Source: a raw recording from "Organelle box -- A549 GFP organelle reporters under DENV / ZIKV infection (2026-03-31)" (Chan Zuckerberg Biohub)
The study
Live A549 human lung adenocarcinoma cells, each well carrying one GFP-tagged organelle marker, were imaged in 3D every 6 h on a spinning-disk confocal, either uninfected (two replicate wells) or infected with dengue or Zika virus.

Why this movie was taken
It is one of 9 fields from the dengue well (C4) with the peroxisome marker PEX3; 17 uninfected fields (wells A4, B4) share the marker, layout and contrast for comparison. Left panel: GFP-PEX3, a maximum projection that may not span the whole cell depth, shown with gamma 0.7, so the brightest parts can saturate. Right panel: label-free phase of the same field, one plane. No channel reports which cells are infected. There are 4 frames, at 0, 6, 12 and 18 h after the first; filming began a few hours after virus was added, exact delay and dose not given. Scale 0.352 µm per pixel. Cells can move, divide or detach unseen between frames. Bleaching, drift and focus are uncorrected. The field was not chosen for what it shows and may be uneventful.

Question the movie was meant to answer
Do the number, brightness or distribution of peroxisomes, or the shape and density of the cells, change over 18 h in the dengue well, and does any change differ from uninfected fields?

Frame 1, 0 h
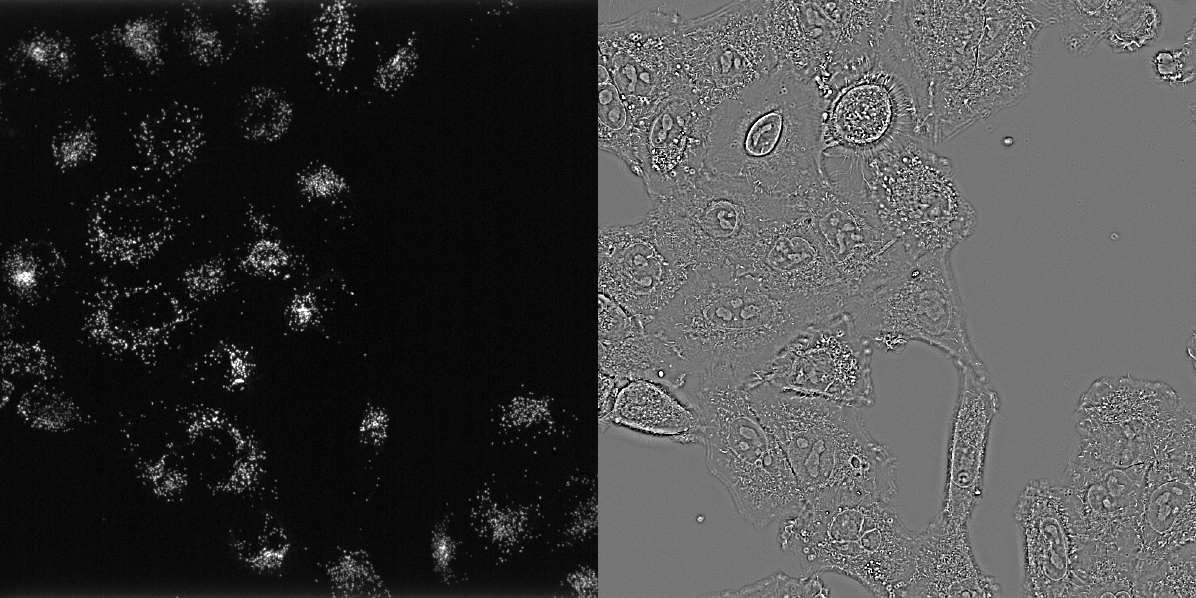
These A549 cells form a lung epithelial sheet whose peroxisomes carry GFP-PEX3. PEX3 sits in the peroxisome membrane and docks PEX19, the chaperone that delivers newly made membrane proteins, so each punctum is probably one peroxisome or a tight group. Peroxisomes oxidise very-long-chain fatty acids, handle hydrogen peroxide, and grow, divide and move along microtubules. They also carry MAVS, which relays RNA sensing to interferon genes. In other work, dengue and West Nile capsid bound PEX19 and peroxisomes became fewer, blunting that signal. The experiment asks whether such a loss, or cell damage, appears here.

At this first time point the cells still hold abundant, separate peroxisomes. Some large, flat cells arrange them in a loose ring around a nearly empty nuclear area, whereas others gather them into a dense cluster beside or over the nucleus, probably around the microtubule-organising centre. Such variation cannot identify infected cells.

Most cells are spread, with clear nuclei and nucleoli, in patches bordering open substrate. One rounded cell is held by radiating retraction fibres, its peroxisomes scattered through it; it is probably preparing to divide, though early detachment is possible. A few cells look contracted or granular, but there is no widespread cell damage.

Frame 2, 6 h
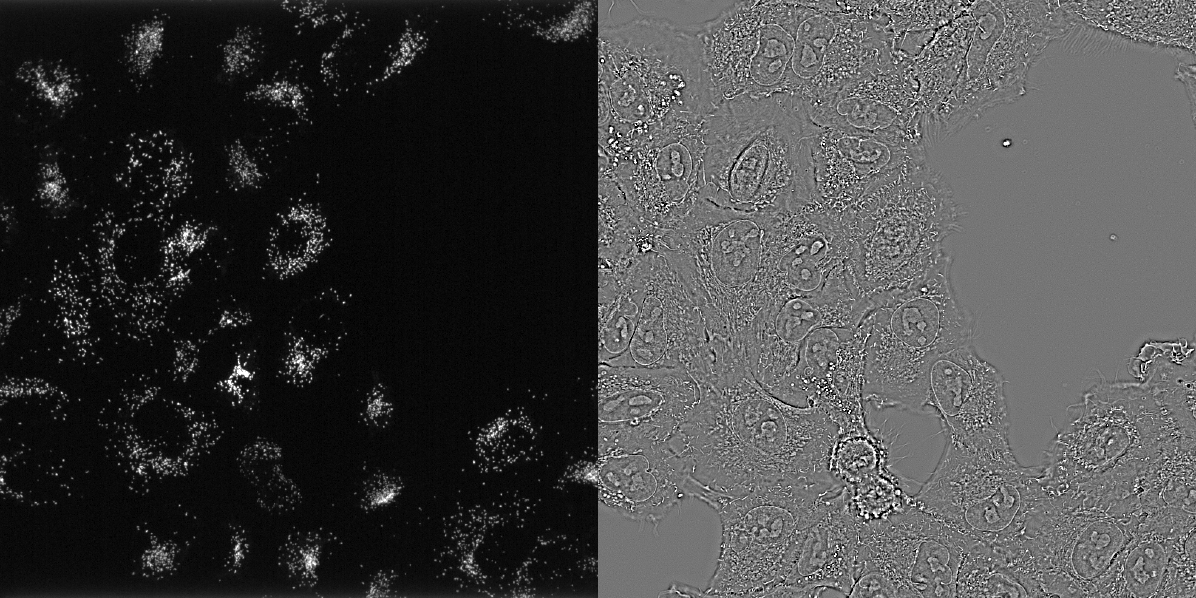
The sheet is still growing and closing its gaps rather than breaking down. Cells have spread across most of the bay in the lower sheet and joined the separate patch beside it. Where the rounded cell stood, two flat cells with clear nuclei now lie, each with its own peroxisome cluster, so it probably divided, as suspected, although the division itself fell between frames.

A new pair of small, rounded, touching cells has appeared at the remaining gap, with faint peroxisomes scattered through both. They are probably daughters sharing out the organelles late in division, but their granular outline leaves early death possible. Their dimness may only mean that tall cells extend beyond the imaged depth.

Peroxisomes remain abundant, with no sheet-wide loss. One cell at the open edge appears to have loosened its dense cluster into a ring. By contrast, the contracted, granular cell is narrower, and its peroxisomes are packed into bright clumps, from crowding, stress or infection; one cell cannot tell us which.

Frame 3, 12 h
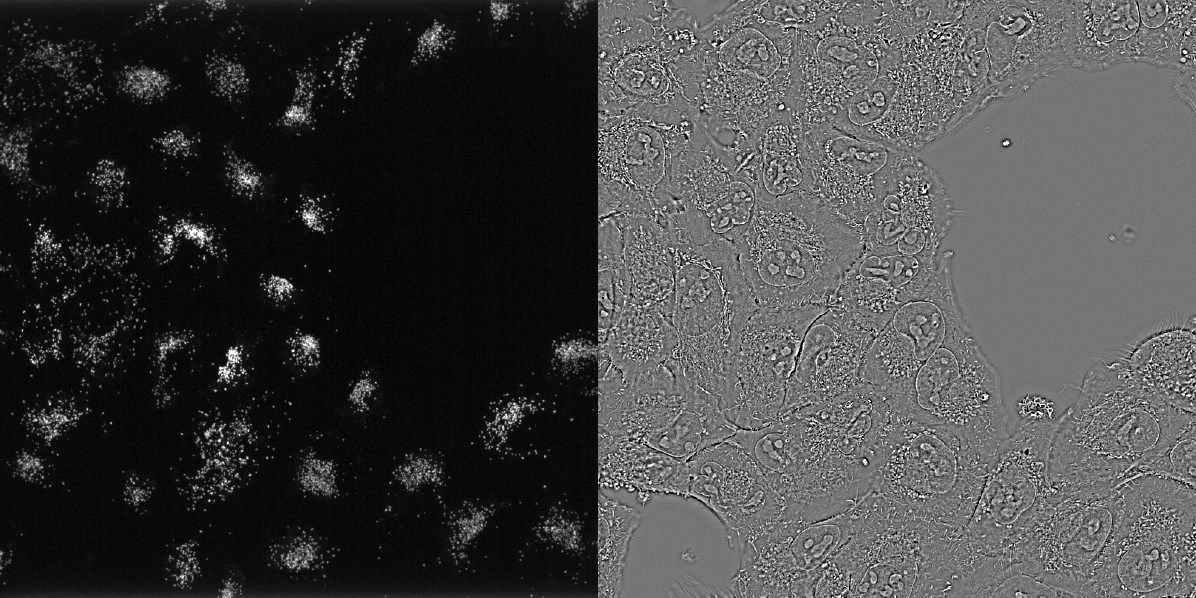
The sheet keeps growing and knitting together, now more slowly. Cells have covered the small gap beside the rounded pair, while the lower-left opening and the large bare area have each shrunk only modestly, by about 10-15%. At the open edge, the cell with the peroxisome ring has been replaced by two smaller neighbours, each with a compact cluster. It probably divided unseen, its daughters gathering their inherited organelles around their own microtubule centres, though cells shifting places could look similar.

Many nuclei are now bean-shaped or lobed, with a granular mass of organelles in the hollow and the peroxisome cluster within it, as expected if the microtubule centre presses into the nucleus. In other work, flaviviruses including dengue also gather ER into large perinuclear replication compartments [PMC10754076], but uninfected wells show the same nuclei, so the shape does not mark infection.

The rounded pair is gone and flat cells fill its place. Re-spreading after division fits, but detachment cannot be excluded. A small granular body without visible GFP-PEX3 sits in the notch between patches, probably a dead cell or fragment. At the edge of the right-hand patch a thick, domed cell has appeared, held by retraction fibres and rich in peroxisomes.

The formerly contracted cell now looks flatter with a clear nucleus; its peroxisomes remain bright and clustered but are more separable, making progressive damage less likely. Peroxisomes elsewhere stay abundant, some compact, others widely scattered.

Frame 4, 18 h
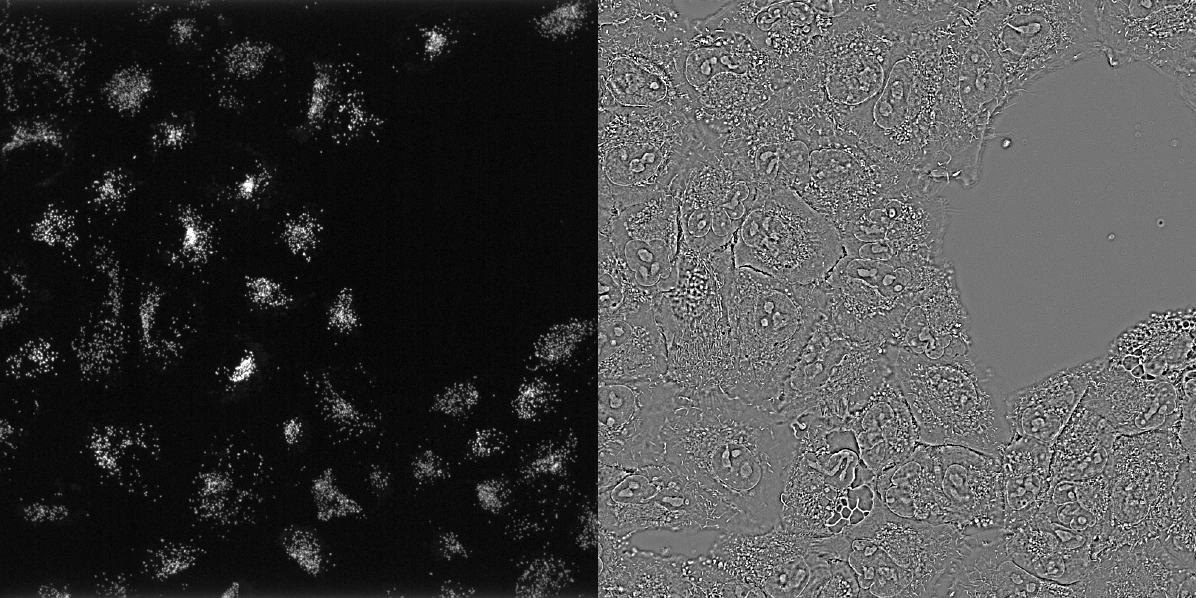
The sheet is still healthy enough to close gaps, but two cells now show a new kind of stress: large, clear vacuoles, roughly 3-6 µm across, fill part of their cytoplasm. One lies in the lower sheet; the other is at the edge of the right-hand patch, where the thick, domed cell stood 6 h earlier, and is probably that cell. A third area farther left holds only small vesicles, of a kind uninfected cells also carry. Swollen endosomes, macropinosomes or ER are possible sources, and in the lower cell some clear pockets could be fluid trapped between cells. Zika vacuolates other cell types [PMC9555206] and dengue exposure vacuolates blood monocytes [PMC8121593], but uninfected stress or early death can too. Four uninfected fields compared showed blebs and small round vesicles but no such clear honeycomb; neither did a second dengue field, so two cells cannot be tied to infection.

These cells have not lost their peroxisomes. In the edge cell a small ring of GFP-PEX3 puncta lines one vacuole. In the lower cell the main cluster lies beside the vacuoles, which hold few puncta, and an arc of puncta curves round a clear area that may be its nucleus.

Elsewhere the broad, scattered peroxisome field on the left has given way to narrower bands, probably as cells divided, moved or became crowded, and many compact clusters still sit in the hollows of bent or lobed nuclei. Cells have covered the notch, where the granular body is gone, and reduced the lower-left opening to a slit. Peroxisomes remain abundant across the sheet, so 18 h brings no evident general loss.

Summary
Peroxisomes oxidise very-long-chain fatty acids, handle peroxide and carry MAVS, which relays RNA sensing. Microtubules and motors position them, and PEX3, with PEX19, installs their membrane proteins. In this A549 sheet they persisted while the cells grew and closed gaps. At 0 h, large flat cells held peroxisomes in loose rings and others in dense clusters, beside one rounded cell. By 6 h two flat cells lay in its place, probably daughters, and the sheet had spread across most of a bay and met the neighbouring patch. A second rounded pair, seen at 6 h, was gone by 12 h, with flat cells where it had been; division is likely but was not seen. By 12 h an edge cell's peroxisome ring had given way to two compact clusters, and many clusters sat in the hollows of bean-shaped or lobed nuclei. At 18 h the sheet had covered most openings except the large bare area. Two cells had large vacuoles but kept their peroxisomes.

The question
Partly answered: no peroxisome loss is detectable at the level of the field. Resolved GFP-PEX3 puncta rose from about 1,880 to 2,220 as cell-covered area grew from about 69 to 84%, so puncta per covered area stayed within 3% of the start; four uninfected fields changed by -2 to +21% and a second dengue field by +16%. Median punctum brightness fell about 8% here and 3% in the other dengue field, but rose 2-12% in the uninfected ones, a difference too small to trust given display scaling, focus and so few fields. Wide rings look commoner early and compact clusters later, but local crowding of puncta rose only slightly and just as much in uninfected fields. Cell number rose from roughly 30 to 45, and nuclei became more often indented or lobed, as also seen without virus. Bare area fell by about half in both dengue fields and by three-quarters or more in the uninfected ones, hinting at slower gap closure, but starting gaps differed and only one dengue well was seen. Infected cells are unmarked, so a peroxisome loss confined to them could be missed.

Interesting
1. Vacuolation at 18 h, in one lower-sheet cell and one at the right-hand patch edge, came without peroxisome loss; in the edge cell puncta lined one vacuole. No comparable honeycomb appeared in four uninfected fields, but nor did it in a second dengue field. It could be virus-driven swelling of ER or endosomes, macropinocytosis or ordinary stress. Stain for dengue NS3 or double-stranded RNA with ER and endosome markers, and score all fields.

2. What appears to be one mid-sheet cell kept bright, clustered peroxisomes at all four times, even after flattening by 12 h. The packing may reflect strong dynein-driven gathering, altered peroxisome division or high reporter expression. Its identity across 6 h gaps is moderately sure. Film every few minutes, stain PEX14 and catalase, and briefly depolymerise microtubules.

3. Peroxisome clusters nest in nuclear hollows. Flaviviruses build perinuclear replication compartments [PMC10754076], and Zika's form around the centrosome [PMC13517270], so a dengue compartment could share this site; uninfected cells nest them too, so ordinary organelle gathering, perhaps with crowding, is the simpler reading. Confidence that this is infection is low. Score nuclear indentation and peroxisome spread against double-stranded RNA and local cell density in 3D.

